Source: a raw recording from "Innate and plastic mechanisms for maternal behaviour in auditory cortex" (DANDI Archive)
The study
Pups away from the nest emit ultrasonic distress calls, and virgin females can learn to retrieve them while co-housed with a mother and litter. The authors imaged calcium in excitatory or inhibitory neurons of female auditory cortex during pure tones, recorded pup calls and calls morphed in tempo, asking how much sensitivity to calls is innate and how experience and oxytocin shape it.

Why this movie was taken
It is one of many recordings, not chosen for what it shows, collected to compare call responses across females with different pup experience. In vivo two-photon imaging of left auditory cortex in mouse EV38 (C57BL/6), a pup-experienced, co-housed virgin female. One grey panel shows a calcium indicator (type not recorded) in excitatory neurons; a cell brightens as calcium rises with firing. Pup calls with changed inter-syllable intervals were played, but sound times are not stored, so no change can be tied to a particular call. Clip 0 to 59.14 s, 232 frames, about 0.26 s apart (raw frames 82-315 of 820). A 3-frame running mean (0.8 s) and 0.9 px smoothing blur brief events. Contrast is fixed; motion and bleaching are uncorrected, so shifts of the whole field are possible. Scale not recorded; orientation may be rotated or mirrored.

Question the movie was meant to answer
Do excitatory neurons in this field change brightness while morphed pup calls are played, and if so which ones, when and for how long?

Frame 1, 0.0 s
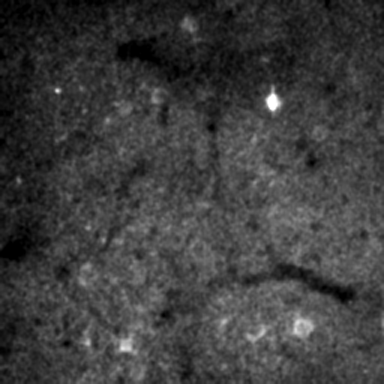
The excitatory neurons of this auditory cortex are mostly quiet at this moment: few cell bodies stand out from the diffuse glow of neuropil, the mesh of dendrites and axons that also carries indicator. In such neurons, sound-driven input from thalamus and other cortical cells triggers spikes, voltage-gated channels admit calcium, and the indicator brightens within a fraction of a second, then dims over about a second as calcium is pumped out. Pup-call syllables arrive several per second, so a response here would probably merge into one transient per call. Changing the inter-syllable intervals tests whether these cells are tuned to natural call tempo, a sensitivity that co-housing may have broadened or sharpened in this female.

Blood vessels, which lack indicator, cross the tissue as dark channels. Beside the long curved one sits a neuron with a bright ring of cytoplasm around a dark nucleus, the usual look of a healthy cell whose indicator stays out of the nucleus; a few fainter rings are probably resting neurons. One compact body is saturated and carries a thin process. It could be firing strongly, or be overfilled or unhealthy with chronically high calcium; one frame cannot decide, but whether it dims will.

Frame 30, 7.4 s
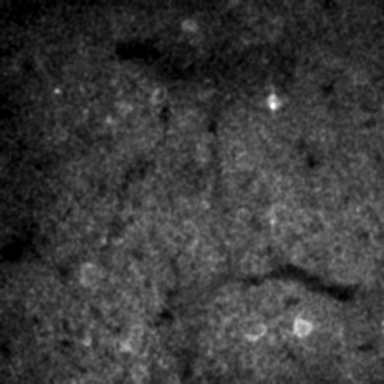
The excitatory neurons are firing sparsely and out of step rather than as one population. The saturated body loses most of its brightness by about 2.6 s, then recovers only partly, which argues against fixed overfilling or permanently high calcium. Its decline probably reflects calcium being cleared after a burst, and the partial recovery could be weaker renewed firing, although a small change in focal depth could also contribute.

Meanwhile a compact spot left of centre flares near 1.3 s and is gone by 2.6 s, so its calcium rise was brief. A previously indistinct neuron below and left of the saturated body shows a faint ring at 3.6 s, a stronger one near 6.1 s, and fades by 7.4 s, suggesting two separate bouts of spiking. The bright cell at lower left also dims, recovers near 6.1 s and dims again.

The ring neuron beside the vessel stays bright throughout. Such staggered transients could be call-driven or spontaneous; without sound times, this cannot be settled.

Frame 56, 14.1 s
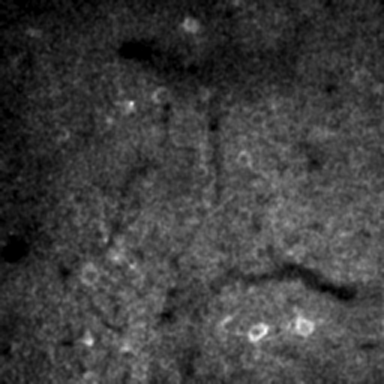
Activity passes from one small set of excitatory neurons to another. The once-saturated body dims steadily and is barely distinguishable by about 10.8 s, which further weakens the overfilled-cell explanation. A decline over some three seconds suggests tapering firing as calcium is cleared, though slow focal drift could contribute.

Near 10.8 s, small puncta and short process segments brighten above the curved vessel, and a compact spot flares against the bright ring neuron. Most have faded by 11.8 s, so these are probably brief calcium rises in dendrites or axons rather than cell bodies. A second compact body at lower left, to the left of the bright cell there, peaks separately around 11.8-13.1 s while that cell changes little.

By 14.1 s the ring neuron's neighbour has gone from a partial arc to a bright, complete ring, a spot flares at upper left, and a ring right of centre, faint at 13.1 s, is clearer. The vessels have not moved, so this near-coincidence more likely reflects shared input, perhaps a call, than refocusing, though a slight focal shift could still sharpen several rings.

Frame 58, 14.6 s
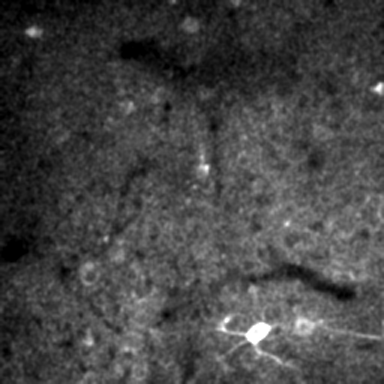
A strong burst is now under way in one of the two ring neurons below the curved vessel. Within half a second its cell body goes from a bright ring to saturated, and its branching processes light up almost together with it. Spikes probably travel back into the dendrites and open voltage-gated calcium channels there. The dark nucleus disappears, perhaps because glare from the cytoplasm swamps it rather than because indicator entered. The long process beyond the neighbouring ring also brightens, but its parent cell is unclear.

Other sites join in the same half second: a cell near the upper left corner, one at the right edge, a small body with an upright process beside the thin vertical vessel, and a punctum above the curved vessel. The diffuse neuropil glow also begins to rise across the field, so many fine dendrites and axons are probably active together. The neighbouring ring keeps its own brightness but stands out less against that glow, while the earlier upper-left spot fades. This is the clearest near-synchrony so far, well beyond chance overlap of independent events, and consistent with shared input such as a call, though spontaneous activity or arousal could produce it too.

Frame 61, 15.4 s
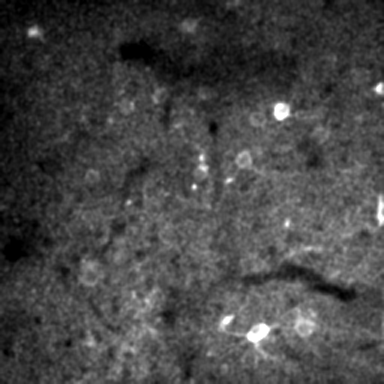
Activity is spreading to a second group of excitatory neurons while the first burst subsides. A cell in the upper right, invisible at 14.6 s, becomes a faint ring by 14.8 s and is saturated by 15.4 s, with a faint process beside it. It lies just beside the place where a body was saturated at the start, offset by about half a cell's width, so it is a neighbour rather than the same neuron firing again. Frame averaging stretches its rise, so the spiking may have begun abruptly. The ring below and left of it strengthens too, as does a second cell at the right edge, perhaps through shared or recurrent input.

The neuropil glow peaks here, about 12% above its usual level and raised in every part of the field, most toward the right. So broad a rise suggests a common drive reaching many cells, whether sound, arousal or spontaneous network activity.

Below the curved vessel, the bursting neuron's dendrites fade before its soma, and its dark nucleus reappears, supporting the glare explanation. Thin dendrites generally clear calcium faster, which fits that order. The hooked process loses its shaft and leaves only a compact body, and since the vessels stay in place this is probably clearance too, although a small focal change cannot be excluded.

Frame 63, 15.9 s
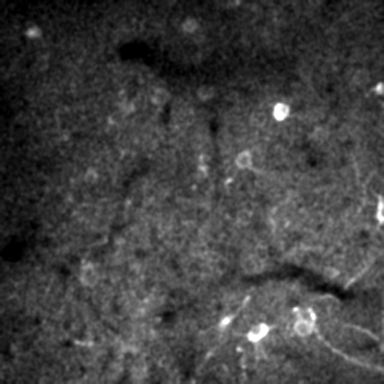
Calcium now fills a set of dendrites while the strongly active excitatory neurons stay loaded. Between 15.4 and 15.9 s, two stubby branches above the neuron right of the burst cell, a long process running away from it, and thin processes near the right edge, beside the curved vessel and at lower left all become vivid. The tissue does not slide and most vessels and resting rings look the same, so a shift in focus probably adds little. In layer 5 neurons of visual cortex the branches of one dendritic tree light up together (PMC6974354), so the processes below the vessel are probably one tree, or a few.

That neighbour's soma hardly changes. The tree may therefore carry a dendritic event that its soma barely shares, or belong to another cell passing close by, whose body lies outside the plane.

Meanwhile, the puncta by the thin vertical vessel and above the curved one fade, as does the ring beside the upper-right cell, and the neuropil glow drops most of the way back. The compact body left of the burst cell now extends along a straight process, so it is probably a dendrite crossing the plane.

The burst cell and upper-right soma remain saturated in places, consistent with slow somatic calcium clearance or continued spiking.

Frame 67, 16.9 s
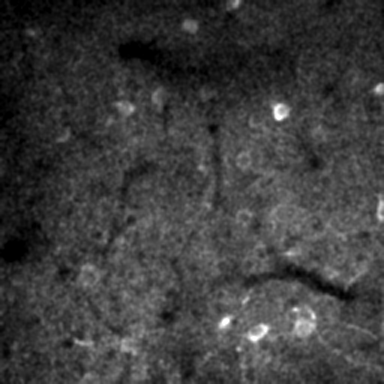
The strongly active excitatory neurons are now winding down, probably as pumps and exchangers clear calcium after firing slows. The burst cell below the curved vessel declines gradually from a saturated crescent to a ring around its dark nucleus, roughly two seconds after its peak. The upper-right soma also dims, later and less, in keeping with its later onset.

The dendrites beside the right-hand neighbour fade as well. The long process, still distinct at 16.6 s, is faint by 16.9 s, and the stubby branches lose about a third of their peak signal over the same second, while the soma stays close to its resting brightness. A fade this gradual suits calcium clearance in thin processes better than an abrupt move of the focal plane. The soma's nucleus looks slightly fuller, so a small focal change could add to it.

Processes near the vessel fade too, and the neuropil glow is back to its usual level, which fits the end of the shared activity rather than an optical loss. A compact body at upper left and one at the top edge brighten; the top-edge one is still rising, so it is probably firing.

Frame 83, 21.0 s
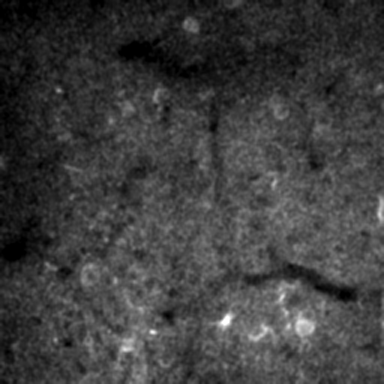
Two separate excitatory neurons fire briefly against the fading earlier burst. The upper-right soma dims to a faint ring by 18.2 s, brightens again at 18.9 s and declines to a faint ring by 21.0 s, so it was probably re-excited while still clearing calcium. A soma left of centre flares at 18.9 s too and is nearly gone by 20.2 s. The ring neurons below the curved vessel show no matching jump, so a field-wide focal shift is an unlikely cause. The neuropil glow also rises briefly by about 5%, which favours shared input, possibly a call, over chance for the pair. A lower-left punctum flares separately near 18.2 s.

The burst cell sinks to a dim crescent, while the dendrites beside its right-hand neighbour are lost by 17.7 s. That neighbour's soma remains a bright ring, at the level it held before the burst, so its brightness is its resting state rather than lingering calcium.

At 21.0 s a beaded process appears between that neighbour and the vessel, as the compact body left of the burst cell and the lower-left cell brighten, along with other fine processes. The vessels and resting rings look unchanged, so this is probably fresh calcium in dendrites.

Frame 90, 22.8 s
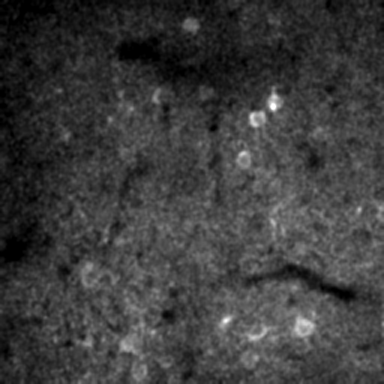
A local cluster of excitatory neurons in the upper right is probably firing in sequence as a brief dendritic event at the bottom of the field dies away. Around 21.3-21.5 s a hooked process, a punctum and the lower-left cell shine at lower left, together with the beaded process below the curved vessel; all then dim over about one to two seconds. The vessel left of centre looks darker by 22.0 s, but other vessels and the resting rings show no consistent change, so calcium clearance explains the fading better than a focal shift.

The first cell of the cluster, absent at 21.5 s, is a bright ring by 22.0 s. It then peaks near 22.3-22.5 s and dims by 22.8 s, while its lower neighbour strengthens and stays bright. A third soma, barely visible at 22.5 s, is partly saturated with an upward process at 22.8 s; it sits where the saturated body lay at the start, so that neuron is firing again. The rings below the curved vessel stay fairly steady, so this staggered activity is calcium entry during spiking rather than refocusing. Shared or recurrent input could link the three cells; a call cannot be confirmed.

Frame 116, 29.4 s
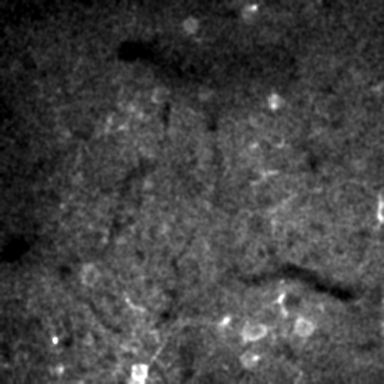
Firing in the upper-right cluster has narrowed to one excitatory neuron, and then a new, scattered group lights up. The first two cells fade to faint rings by 23.8 s, while the third stays bright through 28.4 s, with a dip near 25.6 s, and dims by 29.4 s. Five seconds with a second rise outlasts the clearance expected after one brief burst, so this cell probably kept spiking. A soma beneath the burst cell rises independently: it is bright by 25.1 s, peaks near 25.7-26.1 s, then declines slowly with a smaller second rise near 28.4 s.

From 28.7 s a branched dendrite right of centre lights up with no evident soma. Between 28.4 and 29.4 s a bottom-edge neuron goes from a faint ring to saturated, and a long thin process leading from it lights up, consistent with spikes invading its dendrite. Cells at the right and top edges, a branched process below the curved vessel and lower-left puncta brighten too. The process below the vessel and a hooked one at lower left are the same ones that lit near 21.3 s, and the neuropil glow rises by about 5%. With the vessels in place, shared input, perhaps a call, is a better explanation than a focal shift.

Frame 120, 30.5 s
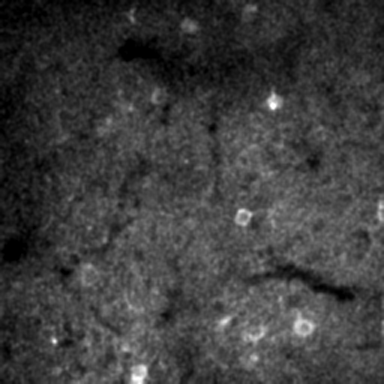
One excitatory neuron right of centre, above the curved vessel, probably begins firing as the scattered group from 29.4 s subsides. Its soma is indistinguishable from neuropil at 30.0 s, a faint ring at 30.2 s and a bright ring around a dark nucleus by 30.5 s. A rise this quick suits calcium entry during spiking, and a dark patch beside it was already visible, so focus alone is a less likely cause, though not excluded.

The bottom-edge neuron keeps a bright soma while its long process fades from 30.0 s and is lost by 30.5 s. Faster dendritic clearance would produce that order. The branched process below the vessel and the lower-left one fade over the same second. They had brightened together and now decline together with the vessels in place, so clearance after one shared event is the simplest reading.

The third upper-right soma brightens again with its upward process, probably through renewed firing.

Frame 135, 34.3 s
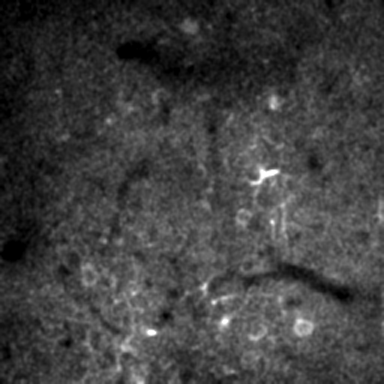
The excitatory neurons active at 30.5 s fall quiet, then a new burst lights up dendrites more than cell bodies. The neuron right of centre is still a bright ring at 31.2 s, weak by 31.7 s and nearly lost by 33.0 s, while the rings below the curved vessel hold steady. That suits calcium clearing after a short bout of spiking. The bottom-edge soma also declines, whereas the third upper-right soma stays bright until 32.3 s before fading, probably because it fired longer.

The branched dendrite right of centre, last bright near 29 s, re-emerges by 33.8 s and is saturated by 34.3 s, joined by parallel thin processes nearby, others at the vessel's left end and a bright spot with fine processes at lower left. No parent soma is evident, so spikes may be invading dendrites of cells outside the plane, or local dendritic spikes may be occurring. The left end of the vessel looks different mainly because a bright process now lies along it; the vessels themselves have not moved. The branch's saturation therefore points to real calcium entry. Shared input, perhaps a call, remains unproven.

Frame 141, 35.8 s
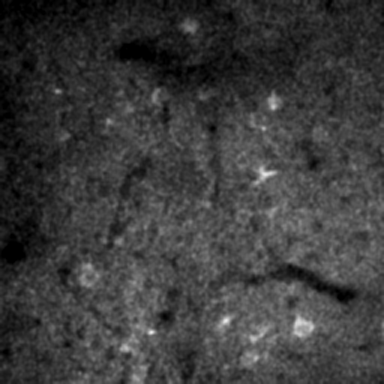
The dendritic burst is dying away, probably because calcium is being cleared. The thin parallel processes and those at the curved vessel's left end fade by about 35.1 s, whereas the branched process stays saturated until then and is only moderately bright by 35.8 s. Thicker dendrites generally clear calcium more slowly, which fits that order, though saturation also hides its early decline.

The faint ring below the branch disappears too. The thin vertical vessel and the segments left of centre look about as distinct as before and have not moved, so there is little sign that tissue shifted through the focal plane; the changes track the active processes instead. The bright lower-left spot declines over the same second and a half.

The soma beneath the burst cell begins to strengthen by 35.8 s, the start of renewed spiking rather than a changed optical section, because its right-hand ring neighbour stays close to its usual brightness.

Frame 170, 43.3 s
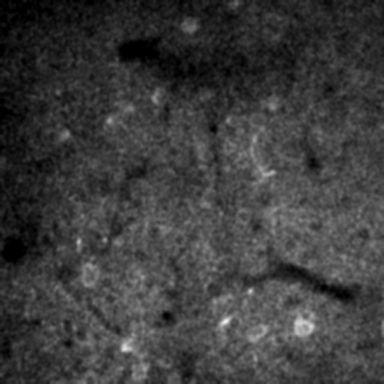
The same branched dendrite probably carries a second calcium burst about four seconds after the one at 34.3 s. It dims by 37.1 s, is saturated again from 37.9 to 38.4 s with a hooked, ring-like structure below it, and is nearly lost by 40.7 s. At 43.3 s it returns only faintly, now continuous with a long curved process. Thin processes around it relight with much the same layout as at 34.3 s, and the vessels stay in place throughout, so these are real calcium rises in one recurring set of dendrites rather than changes of focus.

Other excitatory neurons fire on their own schedules. The soma beneath the burst cell peaks near 36.4 s, is reduced to a bright spot by 37.1 s and fades by 38.4 s. The lower-left cell is bright at 36.6-37.1 s, rises again more weakly near 39 s, then saturates near 41.7-42.0 s, when an upper-left soma with a side process flares and a top-edge cell brightens. Both somata are dimmer by 43.3 s. Shared input, perhaps a call, could link them, but chance remains possible.

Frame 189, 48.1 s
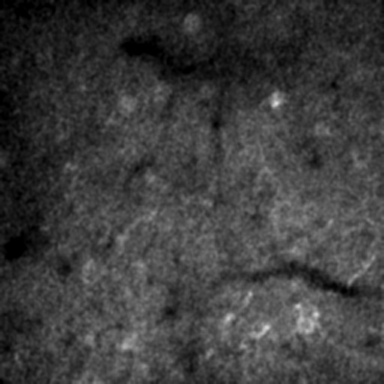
The excitatory neurons pass through a quiet spell before one upper-right cell fires strongly. The branched dendrite flickers weakly, still visible at 43.8 s and again near 45 s, and apart from a short process near the lower-right corner at 44.8 s, little stands out until 46.6 s. By then the upper-right soma, the same one that stayed active from 23 s, is saturated after being faint at best at 45.6 s. It stays bright at 47.4 s while the rings below the curved vessel hold steady, so calcium entry during spiking is much more likely than a focus change. Only the lower-left cell brightens with it, moderately, near 47.1 s, which gives little sign of widespread recruitment.

By 48.1 s that soma has dimmed, but the tissue has also moved, in the one clear displacement so far: the vessels shift together by a fraction of a cell's width, and the ring neurons, lower-left ring included, blur or fade. Part of the dimming may therefore be optical. At the same moment two stubby branches reappear above the burst cell's right-hand neighbour, with thin processes beside the curved vessel, although that soma is no brighter. These are the dendrites that lit at 15.9 s without any such movement, so fresh calcium is likely here as well. A movement of the animal could cause the shift and accompany a change in firing.

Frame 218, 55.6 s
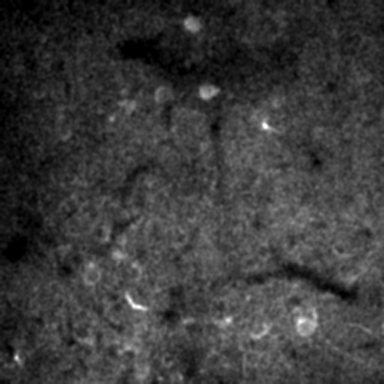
A dendritic tree beside the burst cell's right-hand neighbour fires first, then single excitatory neurons take over. By 48.6-48.9 s its two stubby branches, a long process and thin branches along the curved vessel are vivid, in the layout seen at 15.9 s, and they fade by 49.7 s. The tissue's jolt has largely passed by 48.9 s while the branches are still near their brightest, and the soma shows no matching rise. Calcium entry in dendrites, perhaps of a cell outside the plane, explains this better than focus. An upper-left soma flares at the same time, peaking near 48.9 s and mostly dim by 50.7 s.

The upper-right soma fades over about three seconds. Near 52 s one flank of the burst cell brightens strongly, different lower-left puncta light up at 51.7 and 53.0 s, and the neuropil glow rises by about 7%, a weaker hint of shared drive.

A neuron at the upper end of the thin vertical vessel then probably fires a burst. Its soma is faint through 53.0 s, saturated by 54.0 s with a thin process leading from it, and still moderately bright at 55.6 s after the process has faded. The neighbouring ring and vessels look much the same, so calcium entry and partial clearance explain this. A bent process at lower left strengthens from 54.3 to 55.6 s, when a compact body with a thin tail appears below the upper-right soma. A call cannot be assigned to any of these.

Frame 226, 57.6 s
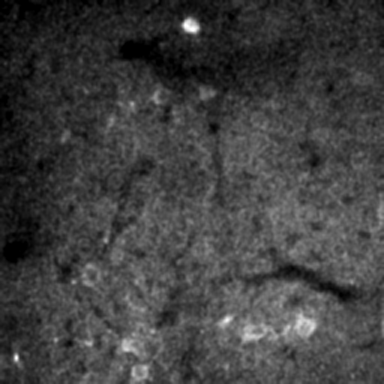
The excitatory neuron near the top edge, above the broad dark vessel, probably fires a strong burst while earlier activity dies away. Its soma goes from moderate at 55.6 s to saturated by 56.3 s, with a faint process below it, and stays bright at 57.6 s after the process is lost. Nearby vessels hardly change during the rise, so calcium entry explains it better than focus. Meanwhile the soma by the thin vertical vessel sinks to a faint patch, consistent with continued clearance, and the bent process and tailed body fade within about a second.

The lower-left cell peaks separately near 56.8 s. Between 56.8 and 57.3 s the whole field slides slightly sideways, back toward where it lay before the jolt at 48 s. By 57.6 s the bottom-edge neuron below the lower-left cell begins to show as a ring, and the burst cell goes from a crescent to a brighter, fuller ring, one flank rising most. The slide is small and mostly over, so renewed spiking is plausible in both, but refocusing could contribute and no call can be assigned.

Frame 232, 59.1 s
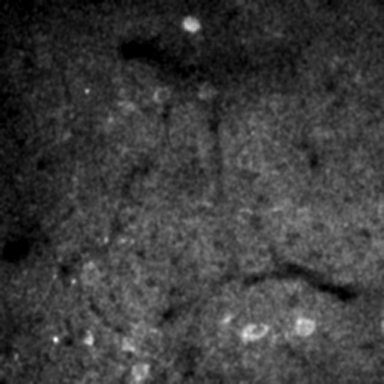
The burst cell below the curved vessel probably fires briefly again, and a bottom-edge neuron fires with it. One side of the burst cell's soma becomes nearly saturated by 57.9-58.1 s, while the compact body to its left and a winding process toward its right-hand neighbour brighten. The process is largely lost by 58.4 s, while the soma remains a bright ring around a clearer nucleus, consistent with faster calcium clearance in thin processes. The compact body fades more slowly. The bottom-edge neuron peaks near 58.1 s and its long thin process lights again, as it did at 29.4 s.

Several lower-left puncta and the hooked process there also brighten near 57.9-58.1 s, and a branched process above the curved vessel is clearest at 58.4 s. Many of these sites took part at 29.4 s as well, and the neuropil glow rises by about 6%. The tissue holds still, so a recurring group of cells and dendrites sharing input is likelier than a depth shift, though whether a call supplied that input is unknown.

The top-edge soma dims gradually, suggesting clearance after its burst. The clip ends with activity still sparse, and no response can be assigned to a call.

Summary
Excitatory neurons of auditory cortex combine thalamic and cortical input. When they spike, calcium enters and the indicator brightens, then dims as pumps clear the calcium. Over this minute, activity was mostly sparse and staggered, as in awake rat auditory cortex, where sounds strongly drive under 5% of neurons at any instant (PMC2214813).

One exception was a field-wide event. From 14.1 to 15.4 s the burst cell below the curved vessel saturated with its dendrites, cells at upper left, right edge and upper right joined, and neuropil brightened everywhere, by about 12% overall. About twice as many sites switched on together as chance would give. Dendrites beside the right-hand ring neuron followed at 15.9 s.

An upper-right cluster fired from 22 s; its third member, the body saturated at 0 s, stayed bright until about 33 s with dips, and fired again at 46.6 s. The upper-right soma at 15.4 s is its neighbour. A scattered group including a bottom-edge neuron lit at 29.4 s and partly again at 58 s. Single-cell bursts came at 54.0 and 56.3 s. The tissue jolted clearly only at 48 s and slid back near 57 s.

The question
The movie answers this partly. Individual excitatory neurons clearly change brightness, but nothing here shows that calls cause it.

The strongest somatic cases, with vessels steady during the rise, are the burst cell (14.3-17 s); the upper-right soma at 15.4 s, which fired again at 19 s; the soma at the 0 s site from 23 to 33 s and at 46.6 s; the soma by the thin vertical vessel at 54.0 s, faint by 57.6 s; and the top-edge soma, saturated at 56.3 s and still bright at 59.1 s. Most events last one to a few seconds; one lasts about ten.

The ring neuron to the right of the burst cell keeps nearly constant brightness, even when dendrites beside it light up. The best candidate for a shared response is the 14-15 s event, with weaker neuropil rises near 19, 25, 29, 52 and 58 s. Moments of excess synchrony also occur in this mouse during pure tones, so synchrony alone does not mark a pup call. Without sound times, call responses, tempo preference, arousal and spontaneous firing cannot be separated.

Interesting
1. The same sets of fine processes light up together more than once: the tree beside the right-hand ring neuron at 15.9 and 48.9 s, a branched dendrite at 28.9, 34.3 and 37.9 s and weakly at 43-45 s, and a group at the bottom at 21.3, 29.5 and 58 s. Their layout repeats while the vessels stay put in all but the 48.9 s case, so I am fairly sure these are calcium events and not focus changes. The timing is irregular. They may be back-propagated spikes from cells outside the plane or dendritic spikes; imaging the parent somata in a second plane would test this.

2. One upper-right cell stays bright from about 23 to 33 s, while other cells flare for about a second. It rises again at least twice in that time, so repeated spiking is likely, although slow clearance or saturation could contribute. Targeted electrical recording during imaging would separate them.

3. The jolt at 48 s coincides with dendrites and an upper-left soma lighting up. The animal's movement may displace the brain and also alter firing; movement is known to confound such signals (PMC7318612). That link is a guess. Pupil and body video with a calcium-independent second label would test it.

